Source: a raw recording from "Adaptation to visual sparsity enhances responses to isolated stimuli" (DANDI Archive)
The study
The authors image genetically targeted neurons of the motion-vision pathways in the optic lobe of living, head-fixed Drosophila by two-photon microscopy while the fly views light and dark patterns. They ask how these neurons adapt to stimulus sparsity, that is, whether contrast changes are rare and isolated or dense. The optic lobe is built of repeating columns, neighbouring columns serving neighbouring points of the visual field.

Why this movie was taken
It is one of many recordings across cell types, not chosen for what it shows. Tm1 neurons (OFF-pathway medulla cells) express GCaMP6f (brighter = more calcium) in a female, 2-7 days old (w+; R41G07AD UASGC6f; R74G01DBD/+). One plane; first minute of 15 min, 0 to 59.69 s, 195 frames, each averaging 4 raw frames (about 0.31 s, from the stated 13 frames/s; the file also gives a conflicting rate of 3). Top: fluorescence, fixed contrast. Bottom: difference from each pixel's clip median (grey none, white brighter, black dimmer). Background subtracted and smoothed; no bleaching or further motion correction. Speckle is photon noise; paired black and white edges may be motion; faint stripes may be stimulus light. Stimulus identity and times, and scale, are not recorded; the picture may be rotated or mirrored.

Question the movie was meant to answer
Does calcium in Tm1 neurons change during visual stimulation, and if so when, where, and in which direction?

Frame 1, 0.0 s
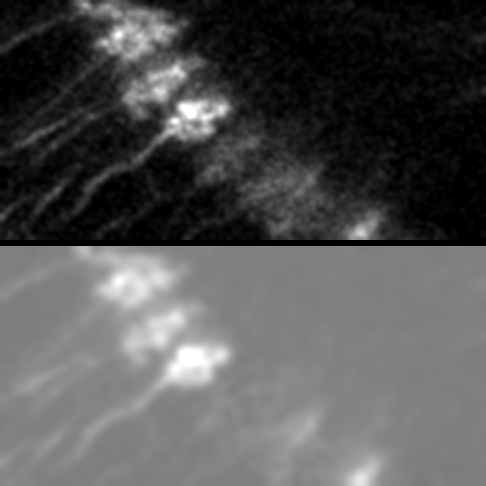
Tm1 neurons carry information about light decrements from the medulla to the lobula. From other work, they receive input largely from L2 lamina cells, which relay photoreceptor signals, and their small columnar cholinergic terminals in the first lobula layer supply T5 cells (PMC6338461, PMC12548851), where OFF-edge direction selectivity first arises. Darkening in one point of visual space should therefore depolarise the Tm1 cell of that column, open voltage-gated calcium channels and brighten GCaMP6f. Here thin, roughly parallel neurites lead into a row of bushy arbors and none visibly continues beyond, so these are probably axon terminals in the lobula, each serving one column or a few overlapping ones. The experiment asks how such signals change when contrast events are rare or dense.

At the start, calcium is already high in part of the row: the second, third and fourth arbors stand two to three times their resting fluorescence above baseline, the first, cut by the field's edge, is raised too, and the eighth, at the opposite edge, is as strong. Several neurites are bright with them. The three dim arbors between are near their median, apart from a modest rise in the sixth and seventh. Without paired dark edges, displacement is an unlikely cause. The patchiness suggests that some columns have just been driven, perhaps by local darkening, but the stimulus is unknown and the onset was not captured.

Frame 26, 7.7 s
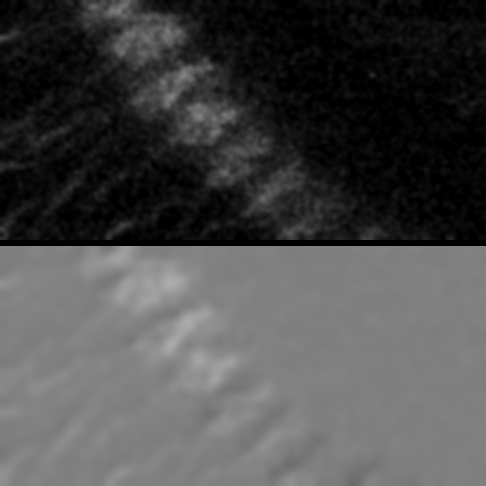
The Tm1 terminals cleared their calcium within about a second, rested, responded weakly in a few columns, and are now being driven again. By 1.2 s the bright arbors and their neurites had fallen close to their medians, leaving the row almost uniformly dim. That similar resting level supports the earlier reading that the initial patchiness was activity rather than uneven GCaMP6f expression. The fall is probably Ca²⁺ extrusion and buffering after the channels closed, blurred by the indicator's own decay. At 4.6 to 5.2 s the second, sixth and seventh arbors rose together by about half their resting fluorescence while those between stayed near rest, and were back by about 5.5 s. No order along the row is visible, so separate columns were probably driven at once. Slight tissue movement then follows.

At 7.7 s the first to fourth arbors rise, by 0.4 to 0.8 of their resting fluorescence and most in the second, with several neurites; the fifth to eighth do not. The row has shifted, but the rise remains when the same tissue is followed, so calcium entry explains it. Probably those columns saw another OFF event; whether it stays there or is the front of something moving cannot yet be told.

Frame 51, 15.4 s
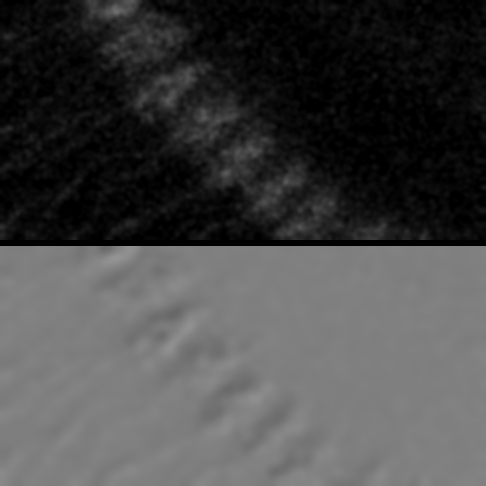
The Tm1 terminals carried the 7.7 s response on along the row as a sweep, then answered a weaker one in the opposite order. By 8.0 s the first to fourth arbors were fading while calcium had jumped in the sixth and seventh to more than three times rest; by 8.3 s those were falling and the eighth, at the far edge, stood highest. Nearly all had cleared by 9.2 s. The 7.7 s rise was therefore the front of a spread that crossed the row in about 0.6 s. Such an order fits a dark edge crossing the visual field and driving successive columns through L2.

At 12.6 s the eighth arbor rose slightly, at 12.9 s the sixth to eighth rose by about half their resting fluorescence, and at 13.2 s the second and third rose by about a third. This is a faint spread back toward the first arbor, though the 13.2 s frame is blurred by movement. In another fly's Tm1 terminals, recorded from the same starting point, spreads in opposite orders occur at nearly the same two times, which favours a scheduled visual stimulus over spontaneous activity. The weaker return may reflect lower contrast, the other polarity or adaptation. The row is now at rest, with mostly paired edges from movement.

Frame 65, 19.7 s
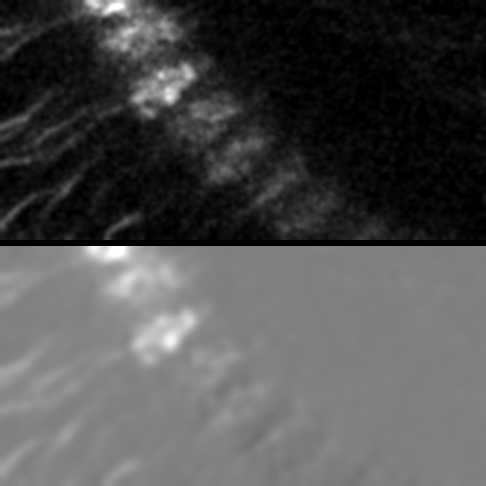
The Tm1 terminals rested for about three seconds, then three neighbouring columns at one end of the row were driven strongly. At 15.7 to 16.3 s the first arbor, at the field's edge, brightened alone, about doubling its fluorescence at 16.0 s; the tissue held nearly the same offset throughout, so calcium entry fits better than sliding. From 16.9 to 19.4 s the row stayed near its median. By 19.7 s calcium has jumped in that arbor and the next two, filling them with bright spots, probably varicosities or overlapping branches, and without dark flanks.

Many neurites brighten too, including one leading into the third arbor, which fits axons conveying depolarisation and opening Ca²⁺ channels along their length. Other bright neurites may end in arbors outside this plane. Calcium rises only weakly in the next two arbors, and paired edges beyond them suggest a slight shift. Such a steep boundary fits column-by-column L2 drive, probably from local darkening. The rise took at most about 0.3 s, but its trigger remains unknown.

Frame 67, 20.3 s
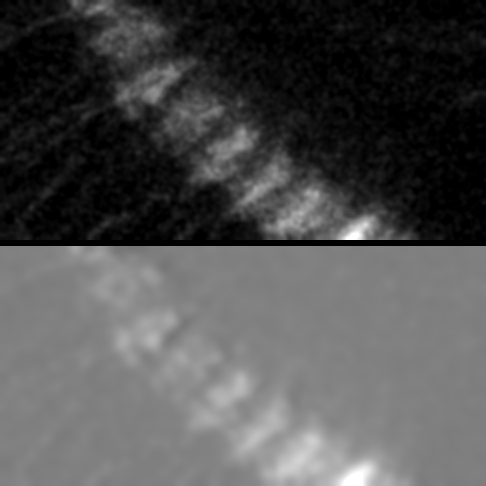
The Tm1 terminals are being driven in sequence along the row, as expected if a dark edge is crossing the visual field. At 19.7 s calcium was high in the first three arbors. By 20.0 s the fourth to seventh have jumped while the first has lost almost half its excess, the second holds and the third still rises; by 20.3 s the brightest is the eighth, at the opposite edge, at about six times its resting fluorescence. Tissue movement is slight beside that gain. The sharp boundary at 19.7 s was therefore probably the front of this sweep rather than the limit of a fixed local darkening.

Arbors already passed lose most of their signal between 20.0 and 20.3 s, which suggests brief L2 drive and rapid Ca²⁺ clearance, although a focus change may exaggerate the fall. The neurites serving the first arbors dim by 20.0 s, while one leading toward the sixth brightens. The fourth arbor joins the sweep but gains less than its neighbours, perhaps from weaker drive or poorer sampling in this plane. Differing response delays to simultaneous darkening, or lateral spread between columns, cannot be excluded.

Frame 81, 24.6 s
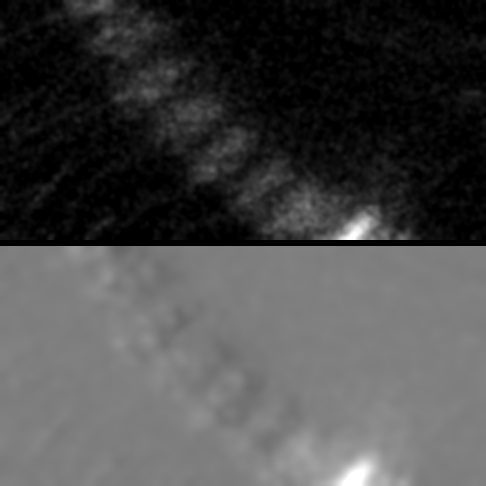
The Tm1 terminals ended their row-wide response within about 0.6 s, then responded in single columns. By 20.9 s calcium was near the median except in the fourth and fifth arbors. The fourth then rose further, reaching about 0.7 of its resting fluorescence above rest at 21.2 to 22.2 s, and rested by 23.1 s. Its filled interior lacks matching dark flanks, so calcium entry fits better than displacement. Its slower rise and fall could mean longer or repeated L2 drive.

At 24.0 s paired edges show tissue movement; by 24.6 s the edge arbor is very bright again, with a weaker rise in the seventh. The row has shifted slightly along its length, but when the same tissue is followed the edge arbor stands more than six times its resting fluorescence, so displacement cannot account for it. Probably local darkening drove those columns, but a focus change or spontaneous event remains possible. The row-wide response began at the other end, so this could also be the start of another spread, which later arbors would have to show.

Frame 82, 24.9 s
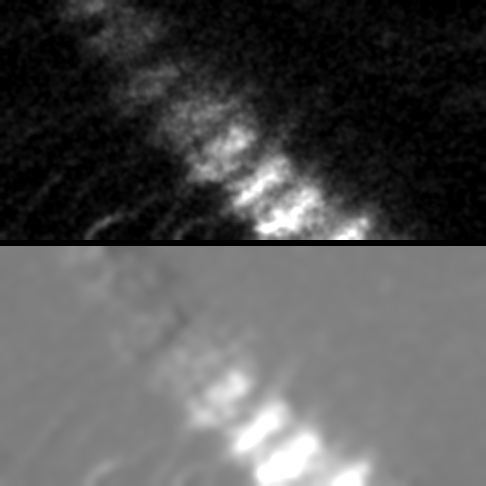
The Tm1 terminals are now being driven from the far edge back along the row, the reverse of the order at 19.7 to 20.3 s. At 24.6 s calcium was high in the eighth, edge arbor and slightly raised in the seventh. Within about 0.3 s the seventh, sixth and fifth have jumped, the fourth rises weakly and the first three stay near their medians. The eighth remains high but less bright, though movement may have carried part of it out of view. Two or three neurites also brighten, fitting depolarisation along the axons. The arbors fill without matching dark flanks, so calcium entry dominates over displacement.

The 24.6 s response, which I read as local darkening, was therefore more likely the leading edge of this spread. A dark edge crossing the visual field the opposite way would recruit columns in this order through L2, with Tm1 following local darkening whichever way it moves. Unequal delays to simultaneous darkening remain possible; the first three arbors have yet to respond.

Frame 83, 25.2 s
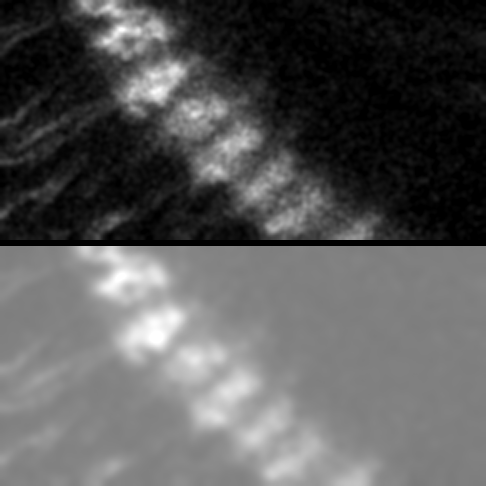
The Tm1 terminals have now carried the reverse spread through to the other end of the row. Calcium in the first three arbors, near their medians 0.3 s ago, has jumped, and the fourth has risen moderately. The fifth holds about level, while the sixth to eighth have lost much of their signal but remain above their medians. The spread has crossed the row in about 0.6 s, much like the opposite sweep at 19.7 to 20.3 s.

The active axons shift too: neurites farther toward the first arbors brighten, including one leading to the third, so depolarisation probably reaches each terminal along its own axon. The row moves slightly, but the absence of dark flanks favours calcium entry.

This reversal argues against fixed delays in each column, which would repeat one order. Dark edges crossing in opposite directions, relayed column by column through L2, fit best, with Ca²⁺ clearance trailing behind. Separate local darkenings or lateral spread remain possible.

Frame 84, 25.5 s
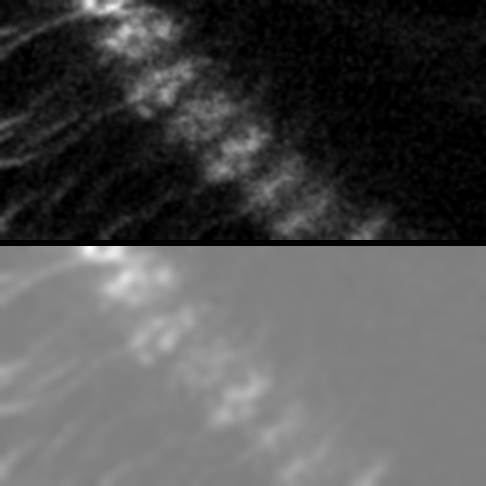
The Tm1 terminals are finishing the reverse sweep: drive has reached the last column, at the first-arbor end, while calcium falls behind it. The first arbor, cut by the field's edge, brightens further and now stands out most. The axon running to it also brightens, while several neurites serving columns farther along fade, which supports the earlier idea that each terminal is driven along its own axon. The second arbor dims moderately. The third loses about two thirds of its peak within 0.3 s, and the fourth to eighth fall by half or more to a similar modest excess, 0.7 to 1.0 of their resting fluorescence.

This trailing decay suggests that L2 drive to each column is brief and that Ca²⁺ is then extruded and buffered, with GCaMP6f lagging behind. A dark edge leaving this part of the visual field remains the likeliest cause. The row has also shifted, so movement or focus may exaggerate the first arbor's gain, but the arbors' broad dimming without matching dark flanks is mainly a calcium fall.

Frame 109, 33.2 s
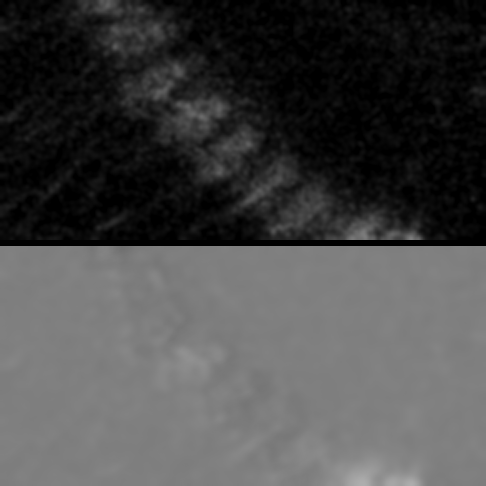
The Tm1 terminals have cleared the reverse sweep's calcium, rested for several seconds, and are now ending a weak sweep toward the far edge. By 26.8 s nearly all arbors and axons had returned to their medians, so no prolonged drive outlasted the sweep. The main exception was what is probably a ninth arbor, cut by the field's edge, which flashed alone at 26.2 and about 28.9 s with the tissue hardly displaced.

At 32.3 s calcium rose in the third to seventh arbors, by 0.2 to 0.7 of their resting fluorescence; at 32.6 s the seventh and eighth rose further while the third to fifth faded; now only the eighth and ninth are clearly raised. The order runs from the first-arbor side to the far edge, as at 7.7 to 8.3 s and 19.7 to 20.3 s, so the present edge response is the tail of this spread rather than an isolated local event. A contrast edge driving successive columns through L2 fits best. The third arbor's rise is only about a fifth of that at 20.0 s, so the stimulus was probably weaker or of less effective polarity, or the pathway adapted. The second arbor barely responded and the first not at all.

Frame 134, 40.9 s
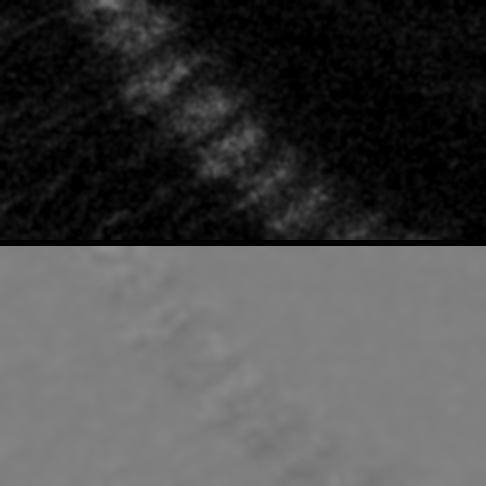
The Tm1 terminals cleared the 33.2 s edge response, then answered a weak spread in the reverse direction, and are now at rest. By 33.8 s the eighth arbor had fallen back while the fourth, on its own, rose by about a third of its resting fluorescence and cleared within 0.5 s. The probable ninth flashed alone at 34.8 and 39.4 s with the tissue almost still, so those were probably calcium rises rather than movement.

At 36.9 s the eighth arbor rose faintly, at 37.2 s the sixth and seventh rose by about 0.6 of their resting fluorescence, and at 37.5 s the fifth rose most while the fourth and third rose slightly. The order runs away from the far edge, and it follows the weak opposite sweep by about 5 s, the same gap as between the strong sweeps at 19.7 and 24.6 s. Probably an edge crossed back over the same visual field and drove these columns through L2, too weakly to register in the first two arbors. From 37.8 to 40.9 s all but the ninth stay near their medians, so the columns probably received little drive; responses much shorter than a frame remain undetectable.

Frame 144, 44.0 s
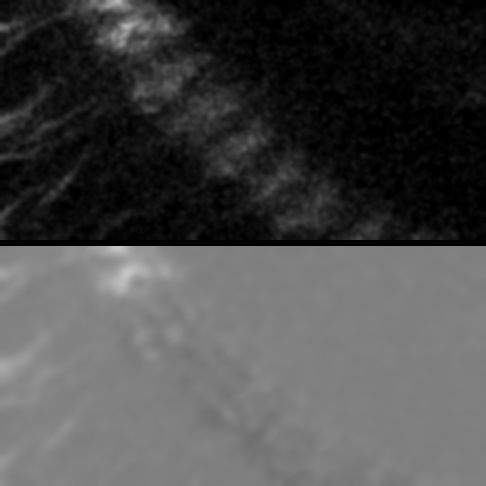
The Tm1 terminals rested for roughly another 2.5 s, then the columns at the first-arbor end were driven strongly. Through 43.4 s the arbors stayed near their medians with mixed movement edges. By 44.0 s calcium has jumped in the first and second arbors, filling much of the second, while the third shows only weak bright spots and the fourth to eighth show no clear rise. The row has shifted slightly, but bright arbors without matching dark flanks favour calcium entry.

Several axons brighten in the same step, including some that seem headed beyond the second arbor. They may supply active terminals outside this plane, or their calcium may have risen before that of their own terminals; the sampling cannot separate these.

The pattern resembles 19.7 s, when a similar set of arbors and axons preceded spread along the row. Probably a dark edge is entering these columns' visual field and driving them through L2, but local darkening or a spontaneous event remains possible until the later arbors respond.

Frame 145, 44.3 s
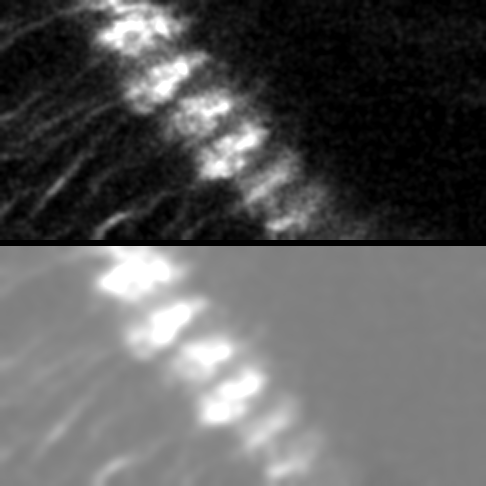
The Tm1 terminals are now being recruited along the row from the first-arbor end, so the 44.0 s response was probably the front of a sweep rather than a local event. Within about 0.3 s calcium climbs further in the first and second arbors and jumps in the third, fourth and fifth to four or five times their resting fluorescence. The sixth and seventh rise less, and the eighth shows no clear change. The arbors fill without dark flanks, so calcium entry far outweighs any shift.

The active axons spread the same way: those leading to the fourth, fifth and sixth arbors, at rest 0.3 s ago, brighten with their terminals, as expected if each is depolarised along its own axon. Most axons already active brighten further, although a few segments at the field's margin fade. Probably a dark edge is driving successive columns through L2, in the order seen at 19.7 to 20.3 s. The fourth arbor responds strongly, though still less than its neighbours, as at 20.0 s. The second has not yet begun to clear, so drive there may be recent or longer. Lateral spread between columns remains possible.

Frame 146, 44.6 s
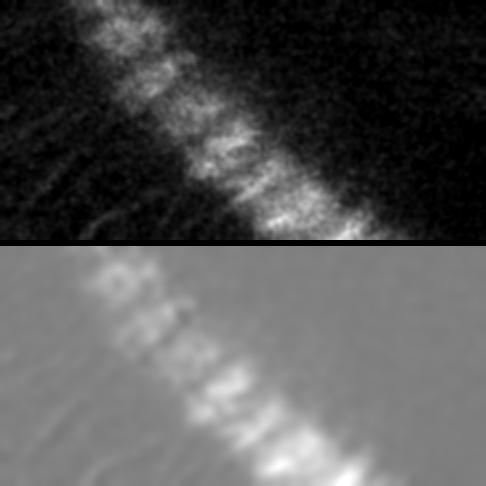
The Tm1 terminals have carried the sweep to the opposite end of the row, and calcium is already falling behind it. Within 0.3 s the eighth arbor, which showed no clear change at 44.3 s, jumps and the seventh fills further, while the sixth stays raised. The second to fourth lose most of their excess, and the fifth falls less but remains well above its median. The axons bright at 44.3 s dim too, so depolarisation along them was probably brief.

The second arbor held high calcium for two frames before this steep fall, so its drive was not prolonged. The row has shifted and looks less sharp, so movement or focus may exaggerate the losses and bring more of the eighth into view, but one focus change would not easily produce this graded fall and rise. The order and roughly 0.6 s crossing match 19.7 to 20.3 s, fitting a dark edge repeating the same path and driving each column briefly through L2.

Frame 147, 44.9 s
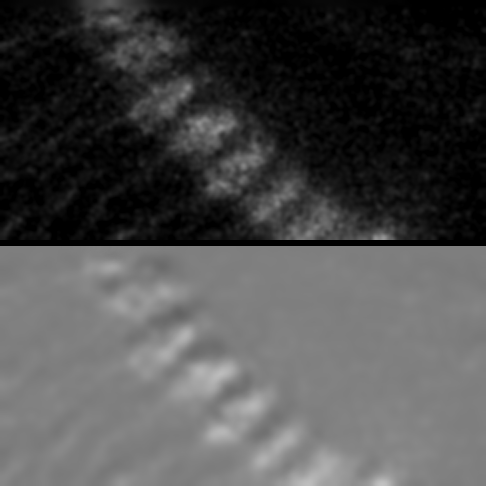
The Tm1 terminals are ending the sweep: calcium now falls steeply along the whole row. The fifth to seventh arbors, raised at 44.6 s, lose about two thirds of their excess. The second and third, driven first, also continue down to about a third above rest. The fourth falls least and keeps about 0.7 of its resting fluorescence in excess. No axon stands out.

The tissue has jumped, mainly toward the field's edge, so the arbors now have dark flanks in the gaps between them. Much of the apparent pattern is displacement, but when the same tissue is followed a graded excess remains, smallest in the second and third and about equal to resting fluorescence in the seventh, where drive arrived later. The jump also carries most of the eighth arbor out of view, leaving its decay unmeasured.

Probably the dark edge has left these columns' visual field, L2 drive has ended, and Ca²⁺ is being extruded and buffered, as after the earlier sweeps.

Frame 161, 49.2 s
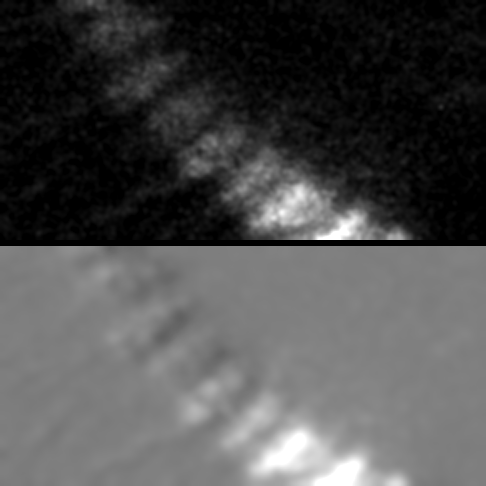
The Tm1 terminals finished the sweep and then responded mainly one column at a time, in no spatial order. Calcium peaked in the fourth arbor at 45.8 s, the sixth at 46.2 s, the third at 47.1 s and the fifth at 47.7 s, each at two to three and a half times its resting fluorescence. Their neighbours were dimmer but not silent: the second to fourth often stood at up to twice rest in this period. The axons leading to the third to sixth arbors brightened with their terminals. Another axon flashed at 46.5 to 46.8 s without a matching peak in any arbor, so its terminal probably lies outside this plane. By 48.6 s the third and fifth had largely cleared.

This scattered order strengthens the column-by-column reading and makes lateral spread a poor explanation for the sweeps. Probably scattered local darkenings drove these columns through L2; spontaneous activity remains possible.

At 48.9 s calcium began to rise in the eighth and probable ninth arbors; by 49.2 s the eighth and seventh are driven strongly, with a weaker rise in the sixth. The row has shifted, leaving mostly paired edges in the second to fourth, but the filled seventh indicates calcium entry. This resembles the reverse sweep's front at 24.6 s, though a local response remains possible until further columns follow.

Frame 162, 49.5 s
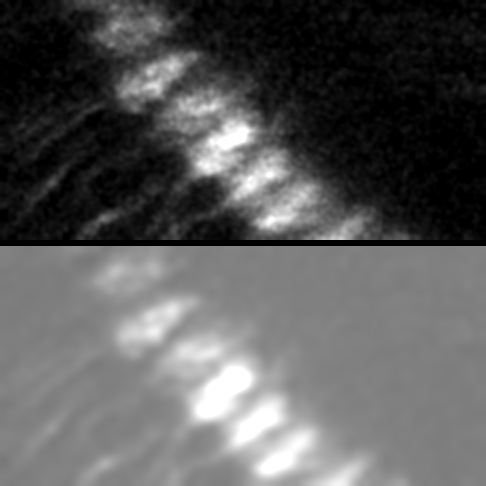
The Tm1 terminals are recruiting columns back toward the first-arbor end, so the 49.2 s response in the seventh and eighth arbors was probably the front of another reverse sweep. Within about 0.3 s calcium jumps in the fifth arbor, now the brightest, and in the sixth, rises strongly in the third and fourth, and less in the second, while the first is still at rest. The eighth has lost more than half its excess, the probable ninth falls with it, and the seventh holds near its peak. Several axons brighten too, including one leading toward the third arbor, fitting depolarisation along each column's own axon.

The row has shifted, but one displacement or focus change would not raise the fifth while the eighth falls. The order matches 24.6 to 24.9 s, fitting a dark edge driving successive columns through L2. The third rises earlier than in that sweep, perhaps because this frame caught a later phase.

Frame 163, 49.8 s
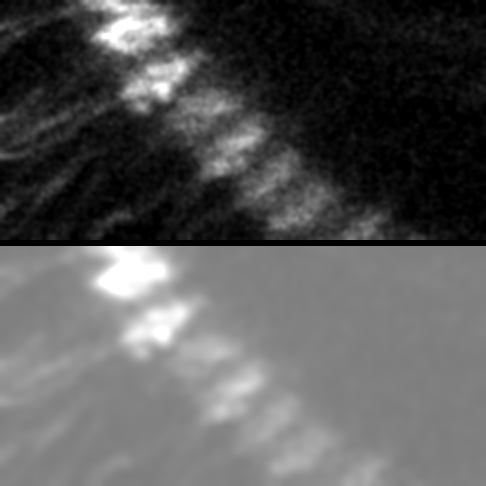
The Tm1 terminals have carried the reverse sweep to the first-arbor end while calcium falls behind it. Within 0.3 s the second arbor goes from a modest rise to the strongest response, and the first, cut by the field's edge, brightens with it. The third stays high and gains slightly, whereas the fifth to seventh lose well over half their excess. The fourth dims by almost half; it took its place in the sequence but peaked lower than its neighbours, as in the earlier sweeps, which suggests steadily weaker drive or poorer sampling of that column rather than delay.

The active axons shift the same way: those on the first-arbor side brighten while ones farther along fade. The row moves slightly, but opposite changes at its two ends, without dark flanks, fit calcium entry and clearance better than displacement or one focus change.

The crossing again takes about 0.6 s, and this frame falls between the 25.2 and 25.5 s patterns, supporting a later sampling phase. A repeated dark edge relayed through L2 remains likeliest; its brief drive leaves Ca²⁺ to be extruded and buffered.

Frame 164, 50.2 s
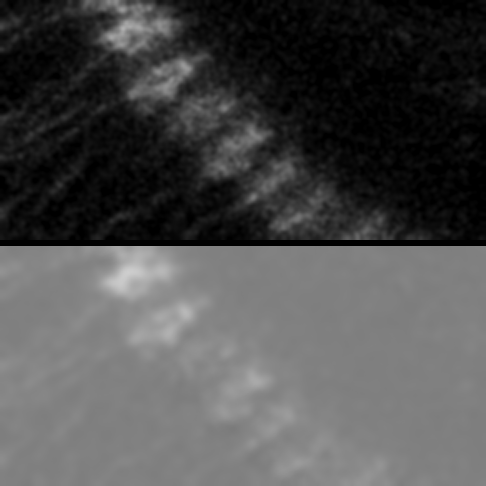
The Tm1 terminals have finished the reverse sweep, and calcium is now falling across the whole row, with no further column recruited in view. The second arbor, the strongest 0.3 s ago, loses well over half its excess, and the first and third also drop steeply. The fourth and fifth fall by about two thirds, and the fourth to eighth, driven earlier, now share a small excess of about 0.4 to 0.6 of their resting fluorescence. The residual calcium is therefore highest where drive arrived last, as expected if each column clears on its own clock after a brief input.

The axons fade with their terminals, so depolarisation along them has probably ended too. They remain finely resolved and the row barely moves without dark flanks, so clearance explains the dimming better than defocus or displacement.

Probably the dark edge has left these columns' visual field, L2 drive has stopped, and Ca²⁺ is being extruded and buffered. GCaMP6f's own decay means the true calcium fall could be faster still.

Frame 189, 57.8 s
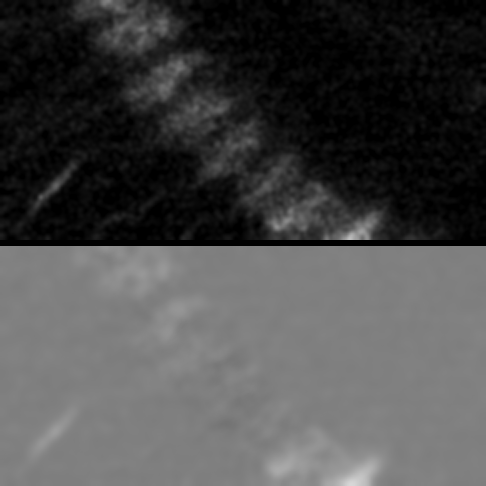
The Tm1 terminals cleared the reverse sweep by about 51.1 s, were driven in changing subsets, and are now ending another weak sweep toward the far edge. At 50.5 to 50.8 s the seventh and eighth arbors rose briefly again. The sixth then doubled its fluorescence at 52.0 to 52.3 s, with a bright axon leading to it; at 52.6 s the third to seventh were up together; the third stood out from 52.9 to 54.2 s and the fifth at 55.1 to 55.4 s. The probable ninth arbor flashed at 51.1, 53.2, 55.1 and 56.6 s, roughly every 2 s, with little tissue shift. Neighbours behaving this differently fits column-by-column L2 drive, or spontaneous activity.

At 56.6 s the third arbor rose slightly, at 56.9 s the sixth and seventh rose by about their resting fluorescence, and by 57.5 s the eighth led, at nearly four times rest; it is now declining. This order and strength resemble the weak sweep of 32.3 to 33.2 s, about 24.5 s earlier, so a repeating edge is likeliest, although the fifth arbor did not respond. One axon is bright on its own and no arbor brightens with it, as at 46.8 s; its arbor probably lies outside this plane.

